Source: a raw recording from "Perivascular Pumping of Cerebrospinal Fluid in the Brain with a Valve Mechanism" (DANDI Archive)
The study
The authors image penetrating branches of the middle cerebral artery in living mice by two-photon microscopy, at two depths (0 and 100 µm), and puff air at the whiskers to study functional hyperemia, the blood-flow response to neural activity. They ask how arterial wall motion could move cerebrospinal fluid along the spaces around these vessels.

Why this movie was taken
It is one of many recordings, not chosen for what it shows, and may be uneventful. Male C57BL/6JRj mouse 309, 104 days old, recording 8, at 100 µm by session name (the file's stock description says 0 µm). One grayscale panel: FITC dye in the blood makes vessel lumens bright, so lumen width reports diameter. The round profile near the centre is the penetrating artery in cross-section; other vessels lie around it. Baseline 0 to 30 s, air puffs 30 to 60 s (protocol timing), no stimulus 60 to 91 s. There are 180 frames, each averaging 30 raw frames (about 0.5 s), so heartbeat pulsation is not resolved. Contrast is fixed; motion and bleaching are uncorrected. Comb-like edges are a scan artefact. Scale not recorded; the view may be rotated or mirrored.

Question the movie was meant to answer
Does the artery's lumen diameter at this depth change around the whisker stimulation, and if so, when and how?

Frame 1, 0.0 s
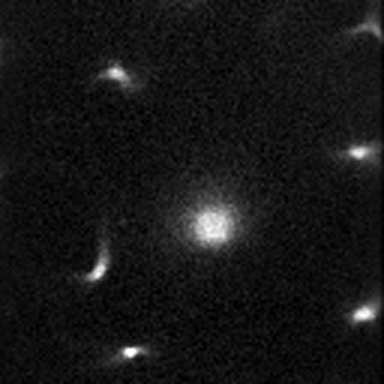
A penetrating branch of the middle cerebral artery dives through the cortex here, carrying blood from the surface down to the capillary bed. FITC fills the plasma, so its lumen appears as a round cross-section, while the short, curved profiles scattered around it are probably capillaries crossing the imaging plane. Almost no vessels lie close to the artery, which fits the capillary-free tissue known to surround cortical arterioles.

The wall itself is unlabelled. From other work, a ring of smooth muscle holds these arteries partly constricted, and astrocyte endfeet and a fluid-filled perivascular space lie outside it. When whisker input activates nearby neurons, signals such as potassium, nitric oxide and prostaglandins relax the muscle, often within a second or two. The lumen then widens and delivers more blood, and the moving wall could displace the surrounding fluid. The air puffs will test whether this artery does so.

At the start of baseline, the artery is open and perfused, with a roughly circular lumen. Its soft margin probably comes from out-of-focus dye and small movements rather than leakage, so the exact wall position is uncertain. One frame cannot reveal its tone; resting arteries also dilate and constrict spontaneously, so the next 30 s must set the reference.

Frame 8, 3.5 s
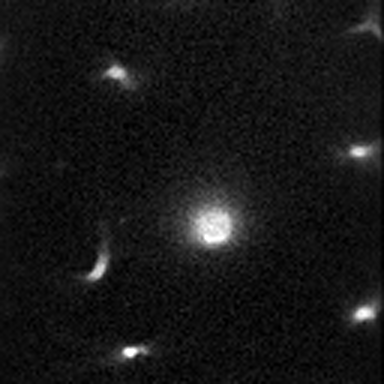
The artery widens very slightly in these first seconds of baseline. Its lumen stays round, but by 3.5 s its diameter is about 5% larger than at the start and its outer margin has moved out a little as well. The smooth muscle has probably relaxed a touch, as it does in spontaneous vasomotion or when an animal is briefly aroused; no stimulus is being given, and behaviour is not recorded. Vasomotion cycles often last around ten seconds, so 3.5 s is too short to call the tone stable.

Dye in the lumen also looks slightly brighter and its margin crisper, so a small shift in focal plane probably adds to the change and makes the bright core appear to gain more than the outer margin does. The neighbouring capillaries stay dye-filled, with only small brightness fluctuations. They therefore remain perfused, and the tissue has not moved much sideways.

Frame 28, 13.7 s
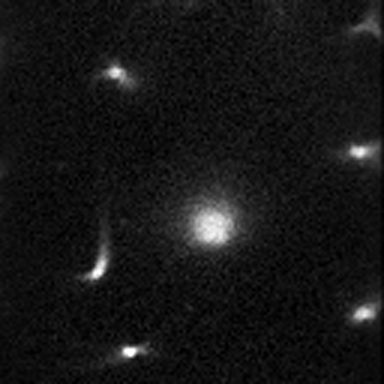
The artery eases back to a steady tone through the first half of baseline. Its lumen stays round and gives up the roughly 5% it had gained at 3.5 s, drifting slowly narrower until it is close to its starting width by 12 to 14 s. About ten seconds is long enough to catch much of a typical slow vasomotion cycle, so spontaneous swings here so far are only a few percent, though slower ones could still be hidden. Smooth-muscle contraction is probably balancing blood pressure, with no strong dilating signal from the surrounding neurons.

The brighter, crisper lumen edge seen at 3.5 s fades over the same period, so a small focus change and a small loss of calibre happen together. The curved capillary nearby now shows a longer faint tail while its bright segment stays put. A slight change in focal depth, bringing more of its sloping path into view, explains this better than newly recruited flow.

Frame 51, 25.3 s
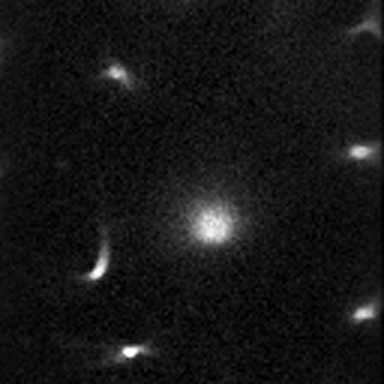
The artery loses a few percent of its calibre as baseline goes on. Its lumen stays round, but from about 16 s it is slightly narrower on all sides, and it is some 4 to 5% below the baseline average around 22 to 26 s. The smooth muscle is probably tightening gently, with no strong dilating drive from the surrounding neurons. The edge also softens near 25 s, so a small loss of focus probably exaggerates the shrinkage of the bright core.

The curved capillary's faint tail fades and partly returns while its bright segment stays filled, which fits its sloping path moving slightly in and out of focus. About 25 s now provide a reference: without stimulation, the lumen wanders slowly over a range of roughly a tenth, from about 5% above to 5% below its average. A widening soon after 30 s that is faster and clearly larger than this would be a plausible response to the air puffs.

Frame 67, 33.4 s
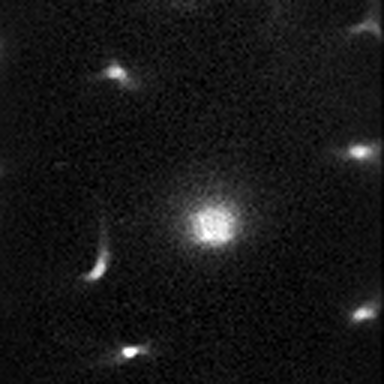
The artery begins to dilate about 3 s into the air puffs. Its lumen keeps its resting width through the end of baseline and until about 32.4 s, edges outward at 32.9 s, and is about a tenth wider than rest by 33.4 s. The edge moves out on all sides while the centre hardly moves, as expected if the smooth muscle relaxes around the whole ring and blood pressure pushes the wall outward. Whisker-driven neurons and their neighbours are probably releasing dilating signals, and the delay fits the one to few seconds known for functional hyperemia in mouse cortex.

This step took about one second, much faster than the slow drift of baseline, and its size already matches the whole range of that drift. The edge is no sharper than before, so focus is a poor explanation. The capillaries hold their positions and brightness apart from a brief flash in one of them, so a general rise in dye signal does not explain it either. Only a second of growth is seen so far, and further widening would settle it.

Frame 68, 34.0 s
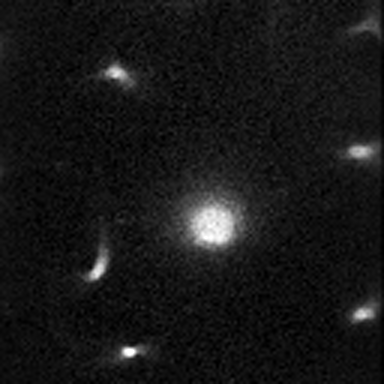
The artery is still dilating. In the half second since 33.4 s its lumen gains about another 5%, which puts it roughly 16% above its baseline width. The outer margin moves out along with the bright core, and the total dye in the cross-section rises as a larger lumen should require. Smooth muscle is therefore probably relaxing quickly under signals from whisker-driven neurons, at a rate of about a tenth of the resting diameter per second.

One capillary that flashed brighter at 33.4 s returns to its usual level, probably because the number of dye-excluding red cells in it changed from one moment to the next. The other capillaries show only their usual flicker, so the arterial change is not a general rise in dye signal or laser power. A depth shift could alter how much of a sloping capillary is seen, but it would not readily enlarge the artery's core and outer margin together.

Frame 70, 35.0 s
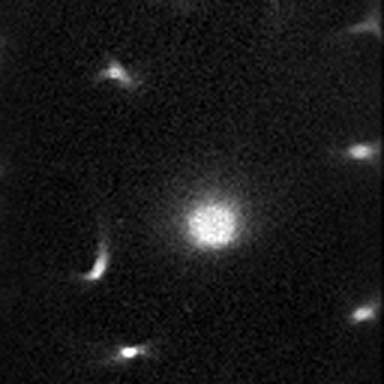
The artery is strongly dilated about 5 s into the air puffs. Its lumen widens by a further tenth between 34.0 and 35.0 s and is now about a quarter wider than at rest, a gain that took only some 2 s. The edge has moved outward by a similar amount in every direction while the centre stays nearly put, as expected if smooth muscle relaxes around the ring and blood pressure pushes the wall out. Its speed and its size, far beyond the baseline drift, fit the dilations of 20% or more reported for active cortex in unanaesthetized animals (PMC7441569). Signals from whisker-activated neurons are the probable cause, though the wall and neurons are unlabelled.

The capillaries do not brighten with the artery, so dye signal is not the explanation. Capillaries on opposite sides of the artery move slightly apart as it swells, by about a seventh of the lumen's gain in diameter. The expanding wall is therefore probably pushing the surrounding tissue outward, although a small depth shift of these sloping capillaries could contribute. The fluid space between wall and tissue is not labelled, so how much fluid moves cannot be seen.

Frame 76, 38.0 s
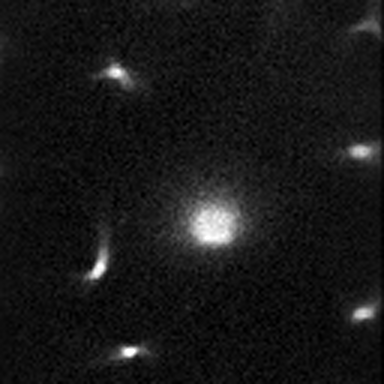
The artery holds its full dilation only briefly and then starts to recover, even though the air puffs should still be running. Its lumen stays about a quarter wider than rest until about 36.5 s, then narrows steadily and is some 17 to 20% wider than rest by 38.0 s. The edge draws in on all sides at much the same pace, as expected if smooth muscle regains tone around the whole ring. The fall is slower than the rise, perhaps because dilating signals fade gradually or because the muscle takes longer to contract than to let go.

The edge does not blur as the lumen narrows, so loss of focus does not explain the recovery. The curved capillary shows a little more of its sloping tail, which suggests a slight depth change alongside it. The capillaries that had moved apart start to draw together again, so the tissue is probably relaxing back as the wall retreats.

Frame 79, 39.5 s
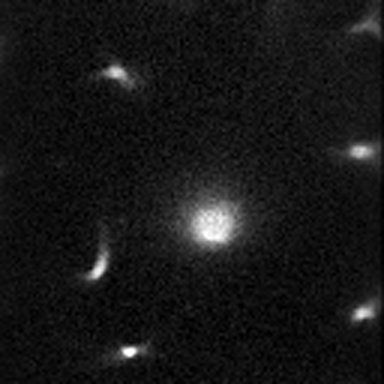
The artery keeps narrowing almost 10 s into the air puffs, but it has not yet reached rest. From 38.0 to 39.5 s its lumen goes from some 17 to 20% to about 10% wider than baseline, and the outer margin moves in along with the bright core. Smooth muscle is probably regaining tone around the whole ring, at about 4 to 5% of resting diameter per second.

The curved capillary's sloping tail also dims a little, while its bright segment and the other capillaries stay filled, which fits at most a small depth change.

In other work on awake mice, penetrating arterioles peaked within the first 5 s and then widened further when whisker stimulation was kept up for 30 s (PMC9780254). This artery shows the early peak but, so far, no second rise. The dilating signals may be adapting as the puffs repeat, or the puffs may be driving this patch of cortex less strongly.

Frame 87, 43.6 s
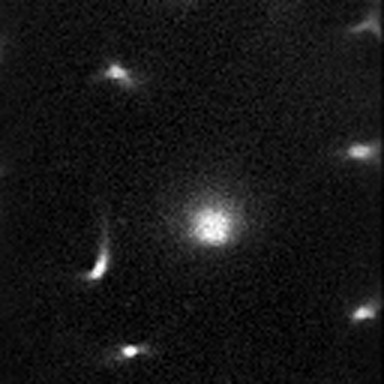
The artery has returned to its resting calibre more than 13 s into the air puffs. Its lumen narrows from about 10% above baseline at 39.5 s to about 4% by 41.6 s, and by 43.1 to 43.6 s it is at or slightly below its baseline average. The whole outline shrinks, margin included, so the smooth muscle has probably regained its resting tone. The dilation that began near 33 s therefore rose in about 2 s and took about 7 s to fade, and it ended while the puffs should still have been running.

The curved capillary's sloping tail reaches a little farther by 43.6 s, while its bright segment and the other capillaries stay filled. A slow change in depth, perhaps from tissue swelling or the animal shifting, explains the tail, but it does not account for the artery's return, because the arterial edge is about as sharp as before. The lack of a dilated plateau suggests that the dilating drive fades or is opposed during the stimulus.

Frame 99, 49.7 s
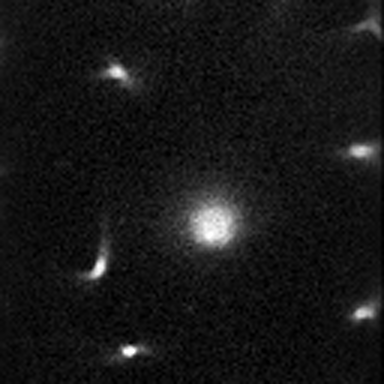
The artery starts a second dilation late in the air puffs. Its lumen first sits slightly below its baseline width, by about 5% near 44 to 46 s, and is back at rest by about 48 s. It then widens quickly, to about 5% above baseline at 49.2 s and 12% at 49.7 s. The edge moves out on all sides, so smooth muscle is probably relaxing around the whole ring again. The small dip beforehand is no deeper than the low point of baseline and does not show an active undershoot.

The arterial edge is, if anything, slightly softer as the lumen widens, so better focus is not the reason. Near the artery's downstream bed, one capillary flickers bright at 47.1 s, dim at 47.6 to 48.1 s and bright at 48.7 s, perhaps as a cluster of red cells passes; the others stay filled.

The puffs have been running throughout, so their start cannot have timed this event. Renewed neural drive, a movement or arousal of the animal, or slow vasomotion could each have released the muscle.

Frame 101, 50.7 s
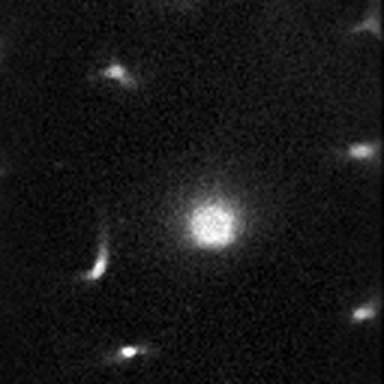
The artery goes on dilating fast and reaches about a quarter above its resting width by 50.7 s, roughly 20 s into the air puffs. Its lumen doubles its gain within one second, from about 12% to 25%, as the edge moves outward on every side. The smooth muscle is probably releasing its tone about as quickly and as fully as it did early in the stimulus, which suggests that the muscle and its signals are not exhausted.

The upper capillary dims a little as the artery fills out, while the curved one does not. A general rise in dye signal therefore cannot explain the artery, and changing numbers of red cells could explain the capillary. Capillaries on opposite sides of the artery again move slightly apart, so the swelling vessel is probably pushing the tissue outward. Whisker-driven signals, arousal or movement, and slow spontaneous vasomotion all remain possible triggers.

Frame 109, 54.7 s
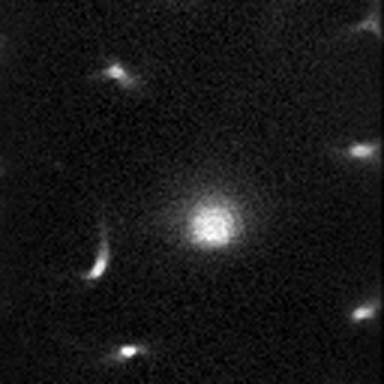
The artery begins to recover from its second dilation while the air puffs should still be running. Its lumen stays close to a quarter wider than rest until about 52.2 s, is about 20% wider at 53.2 s, and is about 14% wider by 54.7 s. As in the earlier recovery, the edge draws in on all sides and more slowly than it went out, so the smooth muscle is probably regaining tone around the whole ring.

The arterial edge is a little softer than in baseline throughout this dilation, which may reflect a slight depth change, but its sharpness does not change with the narrowing. The curved capillary's sloping tail becomes a little fuller, part of a slow increase that does not reverse when the artery does, so it is not a sign that focus created the dilation. Two dilations of similar size, about 16 s apart and each failing to become a plateau, could mean that the dilating drive comes in bouts or that the muscle swings through a slow vasomotion cycle.

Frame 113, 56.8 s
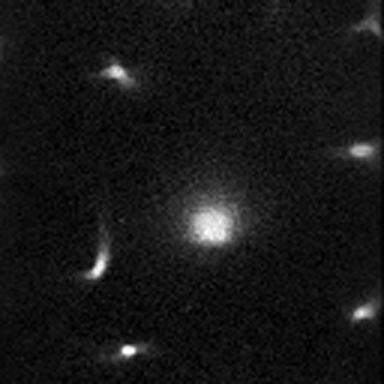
The artery completes most of its return to rest, with the air puffs due to end in about 3 s. From 54.7 to 56.8 s its lumen narrows from about 14% to about 4% above its baseline width, and the outer margin draws in with the core. The smooth muscle is probably tightening back to resting tone while the stimulus is still on, so this second dilation, like the first, does not turn into the sustained relaxation that continued whisker input might have produced.

The curved capillary's sloping tail stays extended, and it and the capillary above it remain filled. Their slight changes fit a slow drift in depth, which is too small and too gradual to account for the artery's narrowing. The artery is still a little wider than baseline, so any response to the puffs ending should be judged against a lumen that is already shrinking.

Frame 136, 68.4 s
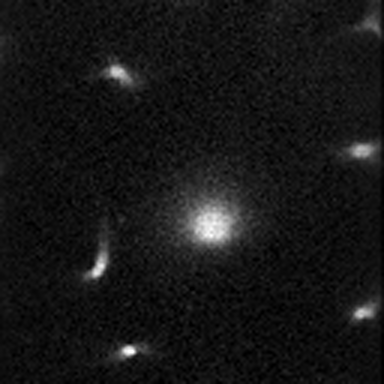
The artery reaches its resting calibre by about 58 s and stays near it as the air puffs end and for the next several seconds, with no clear response to the stimulus stopping. Its lumen remains within a few percent of baseline through about 65 s. Around 66 to 67.4 s the bright core then looks smaller, dimmer and softer-edged all the way around, and it begins to recover by 68.4 s.

An even change could mean that smooth muscle is tightening, and in other work arterioles sometimes constrict slightly below baseline after stimulation. Here, though, the outer halo spreads a little while the core shrinks, and the total dye in the cross-section does not fall as it should in a narrower lumen. Brief defocus, as the tissue or animal shifts, explains that better. The tissue is drifting slowly at the same time, and the capillaries stay filled. The muscle is probably holding near-resting tone, and there is no sign of an undershoot.

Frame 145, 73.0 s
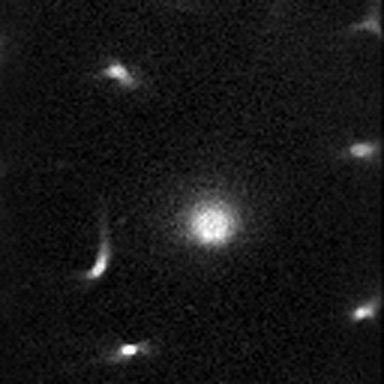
The artery dilates slightly with no stimulus running, about 9 s after the air puffs end. As focus recovers from 68.4 s, the lumen widens on all sides to some 6 to 9% above its baseline width by about 70 to 71 s, and it is still about 6% wider at 73.0 s. The outer margin moves out as well as the core, and the total dye in the cross-section rises by about a fifth, so the smooth muscle has probably relaxed a little rather than the image merely sharpening. A constriction below baseline after the stimulus is not seen.

This event is about a quarter to a third as large as either dilation during the puffs and comes while the vessel is also shifting slightly sideways, so movement of the animal may have accompanied it. A bout of movement or arousal, or slow spontaneous vasomotion, could each cause it. The curved capillary's sloping tail reaches slightly farther, while its bright segment and the other capillaries stay filled.

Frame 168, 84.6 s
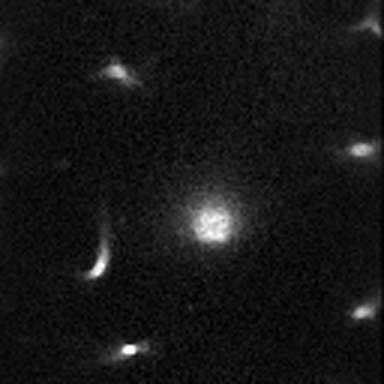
The artery settles back to rest and ends this interval within a few percent of its baseline calibre, about 25 s after the air puffs stopped. Its lumen narrows from about 6% above baseline at 73.0 s to baseline by 75 s and stays there until about 79 s. The bright core then looks fuller and crisper at about 80 to 82 s, and the change has mostly faded by 84.6 s. Smooth muscle is probably holding near-resting tone throughout.

The core's gain near 80 s reaches about a tenth, but the outer margin moves out by only a few percent at most and the edge sharpens at the same time. A focus change therefore explains most of it, with perhaps a slight dilation beneath. Without stimulation, the artery's swings stay far below the quarter gained during the puffs, which strengthens the case that the puffs, or the arousal they bring, caused the larger events.

The curved capillary's tail fades slightly at its far end, and the upper capillary shows more of its faint arms. Both stay filled, which suggests a slight depth change with continued perfusion.

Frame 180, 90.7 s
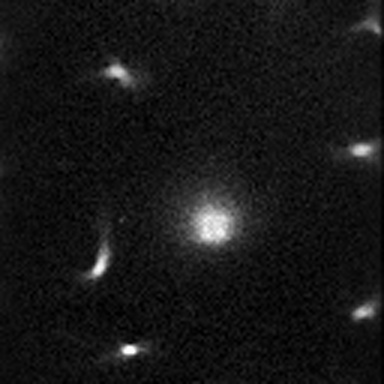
The artery ends the recording close to its resting calibre, about 30 s after the air puffs stopped, so its smooth muscle is probably still holding near-baseline tone. From 84.6 to 90.7 s its lumen stays round, centred and within a few percent of its baseline width. The edge softens slightly from about 87.7 s, but the halo does not shrink, so a small depth change explains this better than constriction. All the capillaries stay filled.

Across the movie, this artery dilates twice during whisker stimulation, each time by about a quarter of its resting diameter. The first dilation starts about 3 s after the puffs begin and peaks at 35 to 36.5 s; the second peaks at about 51 to 52 s. Each rises in about 2 s, fades over several more, and is over or nearly over before the puffs end, so there is no sustained plateau. Unstimulated changes, including one near 70 s, stay within about a tenth. The first event is probably functional hyperemia. The trigger of the second is uncertain, and wall motion too fast to resolve here, including the heartbeat, is untested.

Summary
A penetrating artery carries blood into the cortex through a lumen whose width depends on smooth-muscle tone working against blood pressure. In other work, whisker-activated neurons and neighbouring cells release signals that relax this muscle, and the moving wall may displace surrounding fluid. Only plasma dye is visible here, so muscle, neurons and fluid are inferred.

During baseline (0 to 30 s) the artery stayed round and wandered slowly, from about 5% above its average near 4 s to about 5% below it near 22 to 26 s. During the puffs it dilated twice. It began to widen at about 33 s, was about a quarter wider than rest from 35 to 36.5 s, and was back at rest by 43.6 s. It widened again from about 49 s, reached a quarter above rest at 50.7 to 52.2 s, and was near rest by 57 to 58 s. After the puffs it blurred briefly near 67 s, dilated slightly (6 to 9%) near 70 to 73 s, and then stayed within a few percent of rest apart from a mostly focus-related sharpening near 80 s. The capillaries stayed filled throughout. The vessels drifted together by about a twentieth of the lumen's diameter.

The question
The movie answers this clearly for this trial: the lumen diameter changes. It shows two dilations of about 25% during the puffs, peaking about 5 s and 21 s after their scheduled onset, each rising in about 2 s, fading over several more, and over or nearly over before the puffs were due to end. The 35.0 and 50.7 s frames show the peaks; 31.9, 43.6 and 60 s show rest. The edge moved outward on all sides, the outer margin moved with the core, and the edge did not sharpen, so focus cannot explain either event.

The first dilation has the timing and size of functional hyperemia. In another recording of the same artery at this depth, dilations peak at about 35 and 52 to 53 s, and a shallower recording from the same mouse peaks at about 34 s, so the early response repeats. The second is less certain. There is no sustained plateau, unlike the growing dilation reported for 30 s whisker stimulation in awake mice (PMC9780254). Responses differ between animals: another mouse shows several peaks, one after the puffs ended, and two others little or none.

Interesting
1. The second dilation was as large as the first although the puffs had been running for about 19 s. It could be renewed neural drive, a bout of movement or arousal, or a slow vasomotion cycle, since the peaks near 35, 51 and 70 s lie 16 to 19 s apart. Confidence is low, because three events do not establish a rhythm. Long unstimulated recordings and randomly timed trains, with whisking and movement tracked, would test this.

2. Capillaries on opposite sides of the artery moved slightly apart in each large dilation, by about a seventh of the lumen's gain in diameter, and drew back afterwards; the other recording of this artery shows the same. The swelling wall is probably pushing tissue outward. In other work, tissue beside dilating arterioles moved by 20 to 80% of the wall's displacement (PMC7441569). I am moderately confident, because a repeatable depth shift of sloping capillaries could mimic it. Fast image stacks with labelled tissue and perivascular fluid would show how the motion is shared.

3. The artery's halo is broader on one side throughout, although its edge moves about equally in all directions when it dilates. The vessel probably runs obliquely at this depth. Confidence is moderate, and an image stack through the vessel would settle it.

